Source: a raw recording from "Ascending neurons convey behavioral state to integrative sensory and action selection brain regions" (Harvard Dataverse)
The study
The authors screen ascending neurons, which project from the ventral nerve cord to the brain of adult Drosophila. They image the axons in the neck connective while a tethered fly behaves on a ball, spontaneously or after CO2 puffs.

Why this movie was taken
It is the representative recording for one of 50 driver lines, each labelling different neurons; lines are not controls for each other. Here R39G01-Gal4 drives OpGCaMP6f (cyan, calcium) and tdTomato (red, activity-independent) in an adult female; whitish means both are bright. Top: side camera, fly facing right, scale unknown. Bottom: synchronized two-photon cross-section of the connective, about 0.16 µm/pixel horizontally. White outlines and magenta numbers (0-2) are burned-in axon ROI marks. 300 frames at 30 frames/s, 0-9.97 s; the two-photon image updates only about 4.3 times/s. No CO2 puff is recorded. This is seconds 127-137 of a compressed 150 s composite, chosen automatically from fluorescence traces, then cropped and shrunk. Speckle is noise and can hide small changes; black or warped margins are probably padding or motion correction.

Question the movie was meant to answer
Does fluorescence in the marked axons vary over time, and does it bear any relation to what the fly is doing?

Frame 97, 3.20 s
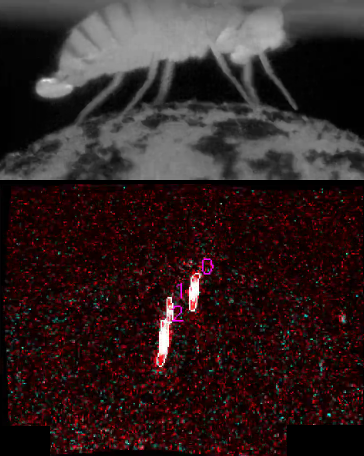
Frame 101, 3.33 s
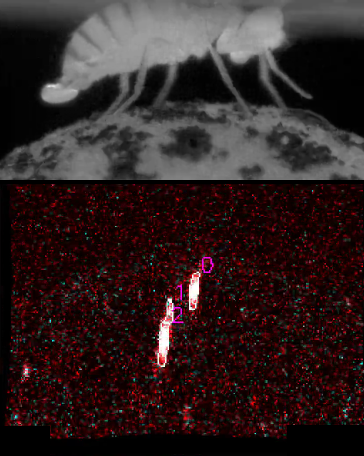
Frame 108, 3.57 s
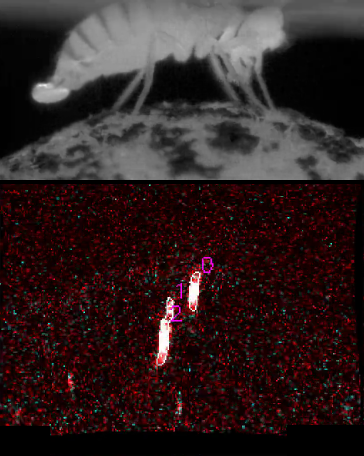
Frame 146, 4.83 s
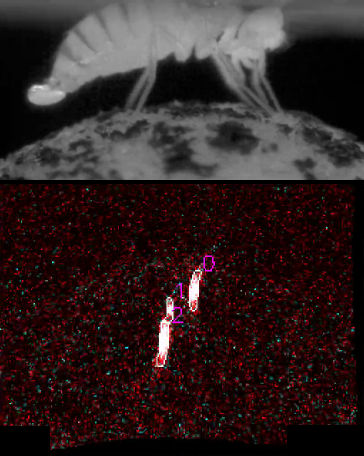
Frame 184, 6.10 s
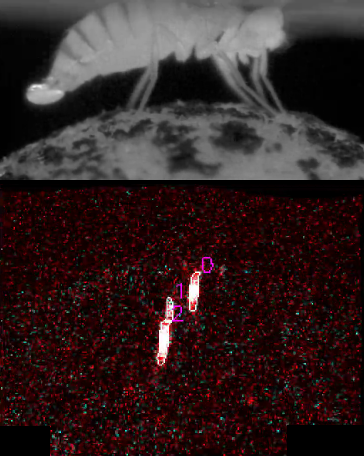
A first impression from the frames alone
Sustained calcium plateau in two axon regions that outlasts walking and best matches abdominal stretch. Seen: the displayed OpGCaMP6f signal in regions 0 and 2 begins to rise at about 3.1-3.3 s, late in the second backward bout. It stays about 10-15% (region 0) and 9% (region 2) above its start until about 8.2 s, while tdTomato is level. The fly stands still for nearly four of those seconds. Established: ascending neurons report body state to the brain, and residual indicator from a short walk should decay well within this time. Inference: the axons carry a slow posture or state signal, with tailward abdominal stretch the closest visible match, rather than a step or walking signal. The background names no such variable for this line. There is only one rise and fall, and part of each core is at the display limit, so the encoding is unproven.

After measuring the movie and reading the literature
Neck axons stay bright while fly stands still
In one recording of one fly, two of three marked nerve-fibre regions running to the brain brightened by about 8 and 12% for roughly five seconds, mostly while she stood still in a changed posture, but this single event does not show what they report.

What the signal means cannot be settled here: no other trial of this line is available, and the one possible test of abdominal stretch came out against it.

A female fly on a ball rests, makes alternating forward and backward steps for about two seconds, then stands almost four seconds with legs gathered and abdomen stretched backwards. She then bends her abdomen onto the ball and moves her hind legs beside its tip. Two of three marked axon regions in her neck brighten late in the stepping and stay bright. This is one event, in one fly, in one movie.

The plateau is real in the displayed images. Region 0 rises 11.9% and region 2 rises 8.0%; the activity-independent red channel changes by less than 1%. Pixels below the display limit rise too, so clipping shrinks the effect. Region 1 is flat and background boxes never change by more than 2.8 grey levels, against 11 and 9 in the regions. Small warping effects remain possible because red is strongly clipped. The excerpt was chosen from fluorescence traces, so finding some change in it is expected.

The earlier, equally still period lacks the elevation, so this is not simple rest. Four still seconds at an even level argue against leftover walking signal.

Abdominal stretch is not the best match. Tail-tip position correlates at 0.57 and 0.58, no better than shifted copies (p 0.13 and 0.15), while the leg-stance interval gives 0.79 and 0.74. Within the plateau, region 0 does not follow stretch at all (rho -0.01); region 2 does weakly (0.42, p 0.12). After the tail snaps down at 7.44 s, region 0 stays about 12-13% up until 8.33 s, longer than a one-second decay predicts; region 2 is less clear. Onset timing does favour stretch, but legs, proboscis and walking changed then too.

The first reader missed a glossy oval at the tail, kidney-shaped when pressed to the ball. It is probably an egg, and the movements resemble published egg-laying actions. It is there from the first frame, so it alone does not explain the rise, and I saw no expulsion.

The nearest paper opened is the source itself, whose main result is that ascending axons carry slow behavioural states. Its text, as searched, names no abdominal-posture or egg-laying variable, and it did not include neurons mainly innervating the abdominal ganglia. This line's trace is probably in its Supplementary Data, unseen. A slow rise before an abdomen bend is known in descending oviDNs. None of four other movies can replicate the event. I rate it a real signal of a known kind, of unknown meaning.

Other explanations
1) Leg or body stance (0.25): middle legs swept forward from about 3.57 to 7.37 s. For: highest correlations, 0.79/0.74. Against: interval was set by eye; the paper found no joint-angle encoding in ANs; the signal stays up for about 0.9 s after the stance ends.
2) Egg-laying or expulsion state (0.15): For: stretch then bend and hind-leg movements, apparent egg. Against: egg present during baseline; no expulsion seen; Methods say ANs with major abdominal-ganglion innervation were not included.
3) Proboscis-extension integration, as in PE-ANs (0.12): For: proboscis correlation 0.43/0.32, shift p 0.026/0.15, movements near 3.6, 5 and 6.5 s. Against: one-step rise; no relation within the plateau (rho -0.02, p 0.93; 0.44, p 0.10) or the first rest (8 updates).
4) Persistence after backward walking (0.1): For: onset coincides with the second backward phase. Against: level for 4 s of stillness; walk correlation -0.02/0.09; no rise after the first backward phase.
5) Rest (0.1, only if conditional on posture): Against: first rest is at baseline.
6) Artefact (0.05): Against: red flat, unsaturated pixels rise, region 1 and background flat. Not excluded: small axial or warping effects, as red is heavily clipped (27-36% of box pixels above 240).

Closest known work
Nearest: PMC10076225 (opened). Same recordings; ascending axons carry slow states such as rest, walking and PE trains. Left as possibly new: only a link to abdominal posture or egg laying, which this movie does not establish.
PMC10356611 (opened): oviDN descending neurons, recorded in the brain, dip at ovulation, rise over seconds to minutes and peak just before the abdomen bend; standing still with abdominal elongation is ovulation. Same: slow rise before a bend in a tethered female. Differs: descending cells; here an egg seems already out, and region 0 stays high after the bend.
PMC10713638 (opened): abdominal-ganglion neurons and motor elements of egg deposition; no neck AN recording in the passages read.
PMC6549446 (opened): oviposition microbehaviours, used to read the side view.
PMC4425497 (opened): mentions SAG and dsx/ET-FLP250 ascending neurons, from the abdominal ganglia, which affect receptivity.
PMC3396843 and PMC6197219: search abstracts only.

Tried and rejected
Dorsal arc length by contour tracing failed (it followed the tether edge) and is not used. Bright-pixel count for the oval was too strict to track it. Silhouette area correlates 0.74/0.72 (shift p 0.026/0.077) and up to 0.84-0.90 with slower smoothing, but includes hind legs and was not counted as stretch. Tail-tip position after the bend is contaminated by hind legs. Ball shift may alias in fast steps, so direction was read by eye. Bleaching, clipping and background explanations were tested and rejected. Selection: the 10 s window was chosen automatically from fluorescence traces, so the presence of a change is not surprising, and its coincidence with behaviour has no independent replicate. Searches for R39G01 and abdominal stretch ANs found no direct match.

